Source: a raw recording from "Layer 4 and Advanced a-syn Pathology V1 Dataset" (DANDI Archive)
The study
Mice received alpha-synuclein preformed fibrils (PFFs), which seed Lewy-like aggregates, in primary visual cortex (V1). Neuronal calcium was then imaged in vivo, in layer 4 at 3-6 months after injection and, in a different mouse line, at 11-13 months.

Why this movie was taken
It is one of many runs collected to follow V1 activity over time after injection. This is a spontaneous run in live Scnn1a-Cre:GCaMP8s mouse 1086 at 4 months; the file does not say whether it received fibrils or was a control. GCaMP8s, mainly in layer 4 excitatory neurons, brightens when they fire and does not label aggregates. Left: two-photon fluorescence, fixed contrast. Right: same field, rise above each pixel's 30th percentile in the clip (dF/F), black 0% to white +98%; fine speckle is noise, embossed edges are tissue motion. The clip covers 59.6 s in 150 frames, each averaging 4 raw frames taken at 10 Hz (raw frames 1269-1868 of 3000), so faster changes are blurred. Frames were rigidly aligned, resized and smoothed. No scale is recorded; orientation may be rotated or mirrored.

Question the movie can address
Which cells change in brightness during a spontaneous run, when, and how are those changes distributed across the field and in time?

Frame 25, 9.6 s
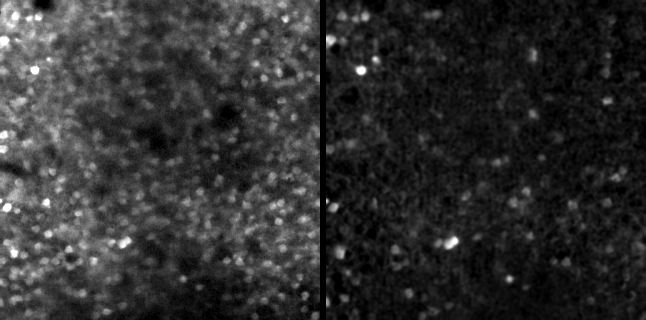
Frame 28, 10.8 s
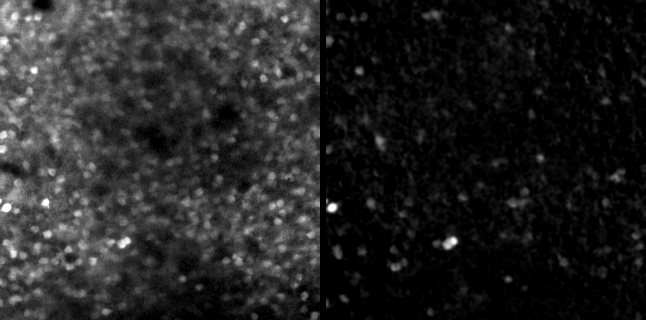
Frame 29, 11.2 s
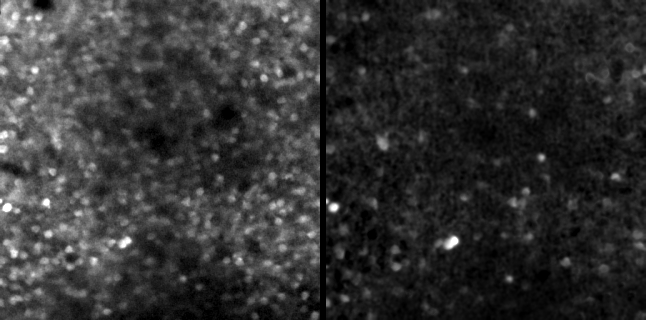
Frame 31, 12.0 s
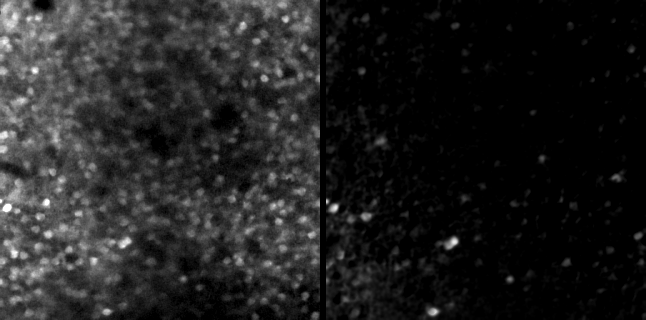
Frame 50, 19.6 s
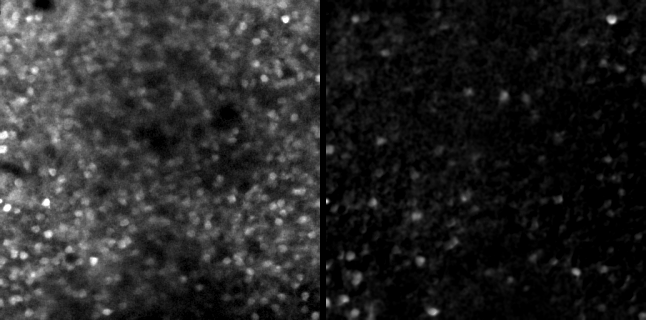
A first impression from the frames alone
One neuron appears to fire about every 10-14 s, with stronger and longer later episodes. By position, one cell body links events that the notes describe separately. It is weakly raised at 3.2 s, clear at 16.8 s and 30.4 s (weak at 28.8 s, still visible at 32-34 s), strong at 42.4-43.2 s, and very bright from about 52 s to the end. The gaps are roughly 10-14 s. The episodes generally grow, and the last outlasts several background swings, so depth changes alone are an unlikely cause. A slow state rhythm, a slow intrinsic or synaptic process, or chance in an often-active cell could produce this. Five loosely defined episodes do not establish periodicity.

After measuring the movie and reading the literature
One visual-cortex neuron brightens in five spaced bouts
One nerve cell in a mouse's visual cortex brightened in five bouts about 10 to 13 seconds apart, and later bouts were bigger overall, but chance would easily produce such even spacing in at least one of the many cells in view, so a rhythm is not shown.

A neuron firing in evenly spaced bouts, out of step with its neighbours, would need a slow clock in the cell, its inputs or the animal's behaviour. The bouts are real; the clock is not shown. The tests that would decide, the full 3000-frame run and behaviour records, cannot be run here, and the field-wide chance test went against a special rhythm.

One soma of 316 brightens near 3.2, 16.0, 28.4-28.8, 41.2 and 51.6 s, always within about 1.6 px. Its onset changes rank first to third against 46 nearby somata, though only seventh at 30.4 s. Removing motion and global brightness leaves every step. The third episode is weak and composite.

Later episodes are larger in area (68, 84, 204, 233, 608 %·s), but peaks are 55, 58, 48, 85 and 94%. Display clipping and the clip's end limit the last bout. Steadily rising bouts occur in 2 of 37 cells here, 1.1 expected, and in 0 of 83 elsewhere. The target was also the brightest late cell, so it was selected partly for growth.

The gaps have CV 0.09. With bout lengths preserved, p is 0.014-0.056 in 6 of 8 bout definitions and 0.14-0.26 in two. The target ranks 8th of 93 cells under the first, and some cell would do as well by chance with probability 0.36-1.0. Counting sub-rises separately gives CV 0.48-0.76. The unclipped autocorrelation is weak (0.16, p=0.20); the clipped trace is stronger (0.30, p=0.018). The test finds strict injected rhythms but misses loose ones.

Against my reading, this movie holds too many evenly spaced cells at low thresholds (12-14 of 93, 4.7 expected), though not at 18% (2 of 37, 1.9 expected); none of the five other movies shows it. Their periods and phases differ. I cannot explain the excess. The population does not rise at the target's onsets, and rises are not commoner at 48-53 s, so neither a shared rhythm nor a shared late switch is supported.

Averaging and excerpting could not by themselves place bouts in one cell, but a one-minute excerpt leaves only five, too few for periodicity.

I infer chance spacing in an ordinary, often-active V1 neuron, about 75%. Its cause and any link to spikes are untested. The nearest opened paper already reports ultraslow periodic activity in a fraction of visual-cortex cells, possibly reflecting running speed (PMC10781645). New here is one unproven example at a shorter spacing. Treatment is unknown, so nothing bears on fibrils. No source paper was found.

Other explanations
1. Brain or behavioural state rhythm, about 12%. For: global brightness has some 12 s power (0.16); the low-threshold excess of regular cells. Against: no population rise at the target's onsets (-0.24, random-time p=0.73), active fraction at onsets 0.07-0.11 vs 0.108 overall, median correlation with other cells -0.07. No behaviour data, so a drive acting on few cells is untested.

2. Cell-specific slow rhythm, about 8%. For: gap CV 0.09. Against: chance in the field 0.36-1.0, weak unclipped autocorrelation, composite third episode, short last gap.

3. Shared late drive for the last bout (could add to any of these). For: a neighbour at x=26, y=264 correlates 0.81 (0.44 without the last 9 s). Against: strong rises are not more frequent at 48-53 s (3.8 cells/s) than at 0-48 s (2.2-4.0). That 9 of the 10 brightest late cells start or restart at 48-52 s follows partly from choosing them late. I drop this as an explanation.

4. Depth or lateral motion, about 3%. For: the 16 s crescent, dy 0.36, 15% of variance. Against: steps survive regression and neighbour ranks. Motion may distort 28-36 s; true depth shift was not measured.

5. Different overlapping cells, about 2%. Against: centroids. For: footprint correlation 0.71 at 16 s.

6. Fibril effect: untestable, injection not stated.

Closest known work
Nearest, opened at passages: PMC10781645, minute-scale oscillatory sequences in entorhinal cortex. Same: a fraction of visual-cortex cells had ultraslow, periodic calcium activity, not organised into population sequences, which may reflect slow running-speed changes. Differs: periods of tens of seconds to minutes, long recordings, viral GCaMP6m, no fibrils, formal per-cell test. Left as new: only one cell's five bouts at a shorter, unproven spacing.

PMC8643497, opened at passages. Same: awake two-photon calcium imaging after alpha-synuclein fibrils; more frequent and larger transients. Differs: somatosensory layer 2/3, striatal injection, 9 months; no periodicity analysis in the passages read.

PMC8376248, opened at passages. Same: spontaneous activity of awake mouse V1 neurons, some locomotion-correlated. Differs: layer 2/3, ensembles; no bout-timing test in the passages read.

PMC5030095, not opened (abstract opening): locomotion and V1 layers 2/3 and 4.

PMC4908144, not opened (abstract opening): slow rhythmic bursting of layer 6b neurons in slices; a lead only.

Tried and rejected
- Left-panel amplitudes for growth: the cell is clipped.
- Uniform-onset null for the gaps (p 0.001-0.03): ignores bout length and selection; replaced.
- Field-wide 12 s rhythm: excess of regular cells at low thresholds only, mixed periods and phases.
- Population average at target onsets: no effect.
- Shared late switch-on, suggested by a check: the rise rate at 48-53 s is ordinary, so dropped.
- Following the cell in other runs of mouse 1086: fields differ.
- Positive control: injected 12 s events found in 100% (no jitter) and 98% (0.8 s jitter), but 35% at 2 s jitter; random events gave p<=0.05 in 10% of 30. The test misses loose rhythms and may be liberal.
- Correction to my first draft: 6 of 8, not 7 of 8, bout definitions give p near or below 0.05.
- Processing: 4-frame averaging (0.4 s) blurs but cannot by itself make 10-13 s gaps in one cell. Slow aliasing of heartbeat at 10 Hz should affect many cells together, and the target does not follow global brightness (inference). The one-minute excerpt limits the count to five, cuts the last bout and sets the 30th-percentile baseline; the 0% floor and 98% ceiling distort amplitudes.

